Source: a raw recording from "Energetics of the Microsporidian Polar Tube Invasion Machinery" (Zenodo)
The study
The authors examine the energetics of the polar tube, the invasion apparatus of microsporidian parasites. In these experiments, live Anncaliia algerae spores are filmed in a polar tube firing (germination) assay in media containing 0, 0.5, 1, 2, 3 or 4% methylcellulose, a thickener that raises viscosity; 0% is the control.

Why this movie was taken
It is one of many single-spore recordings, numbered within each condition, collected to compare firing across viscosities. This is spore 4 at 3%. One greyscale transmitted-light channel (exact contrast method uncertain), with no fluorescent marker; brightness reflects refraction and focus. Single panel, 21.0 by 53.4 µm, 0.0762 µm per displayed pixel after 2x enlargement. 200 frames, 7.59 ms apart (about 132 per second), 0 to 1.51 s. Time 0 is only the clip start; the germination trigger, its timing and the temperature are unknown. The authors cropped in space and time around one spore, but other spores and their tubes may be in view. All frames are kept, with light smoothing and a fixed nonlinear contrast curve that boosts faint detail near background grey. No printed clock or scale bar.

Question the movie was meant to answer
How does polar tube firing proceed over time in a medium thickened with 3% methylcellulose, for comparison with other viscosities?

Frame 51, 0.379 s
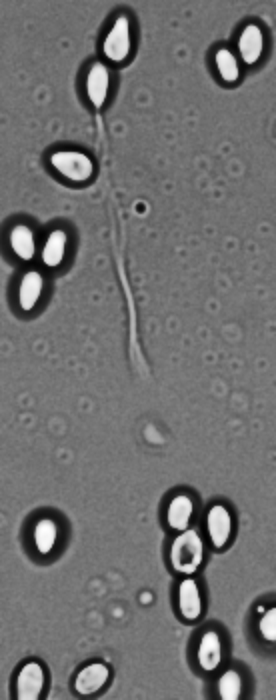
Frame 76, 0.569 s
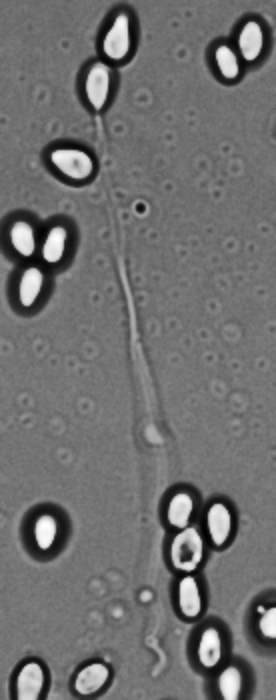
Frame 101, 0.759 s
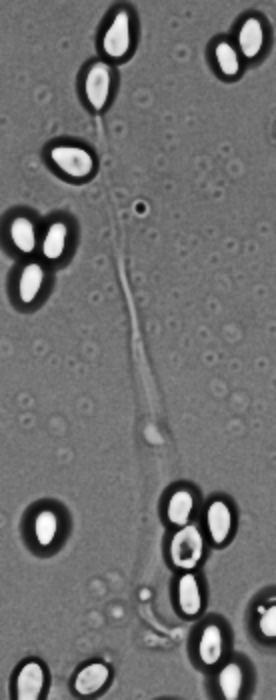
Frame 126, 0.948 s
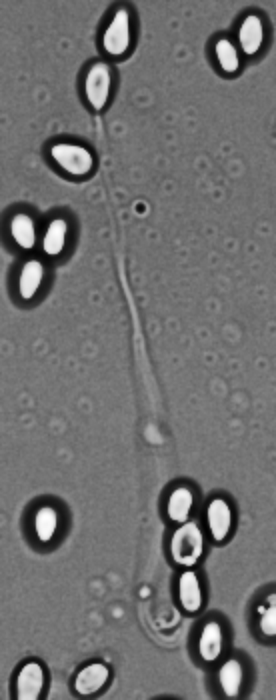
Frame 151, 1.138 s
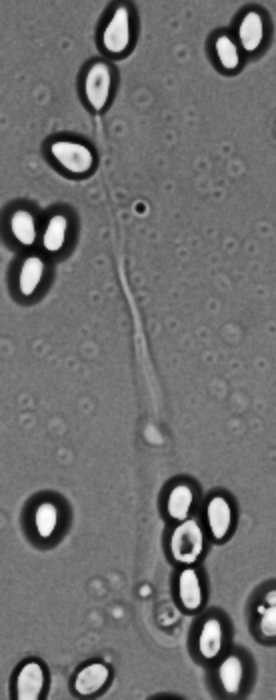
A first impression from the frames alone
Internal change has two stages, and the second outlasts extension. Frames: the bright interior widens and dims during rapid extension, while the dark surround thins without an obvious increase of the whole spore. A central patch then goes on darkening until about 1.14 s, roughly half a second after maximum reach. Neighbouring unfired spores show no comparable change. Inference: the first stage resembles a drop in refractive index (water entry or export of contents) more than gross swelling. The second could be vacuole expansion or continuing cargo transfer through a tube that no longer extends. Brightness alone cannot distinguish these.

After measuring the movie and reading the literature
Fired spore keeps changing after tube's furthest reach
When this parasite spore shoots out its infection tube, its bright interior dulls quickly during the shot, and a dark spot in its middle goes on deepening for about another half second after the tube tip reaches its furthest visible point; this order was timed in two of the six firings examined.

What could not be tested comes first. The tube was followed only in projection, nothing inside the spore was labelled, and out-of-plane tilt was not measured. "After extension" therefore means after furthest visible reach, and the cause is inference.

A microsporidian spore acts as a small, strongly refracting lens. In this clip one Anncaliia algerae spore fires, and its optics change in two overlapping ways. The tube emerges at about 0.11-0.14 s, advances fastest until about 0.45 s and reaches its furthest visible point at about 0.61 s, then curls. During the fast advance the bright core grows from 3.03 to 3.81 um2 and dims from 235 to 214, half done at 0.38-0.39 s. A central patch darkens from 209 to 96, half done at 0.77 s and 90% done at 1.12 s; 36% had happened by furthest reach. None of three measured unfired spores in the same frames darkens.

Some results blur the two-stage picture. Core widening continues after the fast phase, the patch never quite stops, and the outline bulges 1.7% before a net loss of 2-3%.

Across six firings, the lag beyond furthest reach was timed in two: this one and 3% spore 5, where 0 of 3 controls darken but about 58% of the darkening precedes full reach. They may share one acquisition. A third, at 1% and opposite defocus, shows ring change and then core change with reversed sign, but the end of extension is off view. A fourth shows the end state at matched focus; its early core area hardly rose while focus drifted. The 0% control is focus-confounded. The sixth showed nothing by eye. Any effect of the thickener is untested.

The likeliest account is ordinary: dense contents leave, water enters, and an emptying, vacuole-dominated lumen develops while cargo is in transit. Electron microscopy in the source paper shows largely empty, buckled spores with a larger vacuole, and earlier work describes a static-tube phase of 790 +/- 360 ms. A wall dent remains a real rival, and tilt may contribute: rotation alone shifted one neighbour's spot by about 25 levels.

The nearest paper opened is a review stating that the vacuole of another species, Edhazardia aedis, swells mainly after ejection; the original could not be opened. What is left as new is modest: a label-free time course of the A. algerae spore interior, in two firings.

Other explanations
1) Spore-wall dent (buckling). For: source paper finds 100% of spores with expelled nuclei buckled, volume 8.78 vs 5.52 um3, and Model 5 predicts second-stage events at 0.36-0.70 s; here the patch has t10 about 0.35 s and t50 about 0.65 s after tube emergence. Against: no bean profile, smooth rise over about 0.65 s, outline loss only 2-3%. About 0.2; may coexist with the vacuole.
2) Cargo still leaving. For: published static phase of 790 +/- 360 ms, hypothesised to be cargo transit; tip material accumulates after frame 82. Against: no marker. About 0.2 as the main cause of the patch.
3) Roll, tilt or focus. Against: 0 of 3 neighbours darken; in-plane angle stable (-3.3 to -4.6 degrees after about frame 53); at matched focus in spore 3 (frame 1 vs 151) the neighbour is unchanged (203 vs 204) while the fired spore goes 205 to 101. For: rotation alone moved n55's spot by about 25 levels; focus alone changed the spore 3 neighbour's core area by 10-20%; the spore 6 neighbour also changed after frame 111. Out-of-plane tilt untested. About 0.1.
4) Gas or cavitation bubble (hypothesis in source): expected abrupt and strong, seen gradual (inference). About 0.05.
5) Gross swelling in step with the core: contradicted, core minor axis +24% versus outline -2.6% over the clip.
6) Duplicate frames or saturation: excluded.

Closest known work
Nearest opened: PMC10381864 (review, opened in part): states that video of Edhazardia aedis shows the posterior vacuole swelling primarily after tube ejection, thought to help expel cytoplasm. Same: internal change mainly after ejection. Different: another species and an identified organelle. Its primary source, Troemel & Becnel 2015 (PMC4587305), was not available, so its time course is unread and may already show this kind of kinetics.
PMC10942582 (source, opened in part): same species; static EM of vacuole enlargement and buckling, two-stage nuclear transport by fluorescence.
PMC7526891 (opened in part): A. algerae three-phase firing, static phase 790 +/- 360 ms.
PMC10931468 (opened in part): V. necatrix tube elongation, stasis, shortening.
PMC10865828 (abstract opening only): polaroplast passage through the tube.
Left as new: only a label-free time course of the A. algerae spore interior relative to visible tip reach, in 2 firings.

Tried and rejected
First segmentation used wrong seeds, redone in a check. Automatic row-based tip detector followed drifting spores, replaced by a kymograph. Template matching between the main clip and spore 5 peaked at 0.90, no identical view; both names carry acquisition number 47, so they may not be independent. 0% spore 7 could not be timed (focus changes around frames 90-110 and after about 210). 3% spore 1 judged by eye only. Searches found no plot of spore refractility during firing; this is a limited search.
Could processing make it? The asinh display curve compresses brightness, so intensity t50s and the 36% figure depend on it; a monotone curve cannot create a continuing fall or make only one spore change. Smoothing of 0.09 um is well below the core size. Projection and the crop do limit the tube: furthest reach is near the bottom edge (about row 685-690 of 700) and depth is lost. The clip ends at 1.51 s, so the endpoint of the slow change is not seen.
No tool calls remained for further tests after the check.

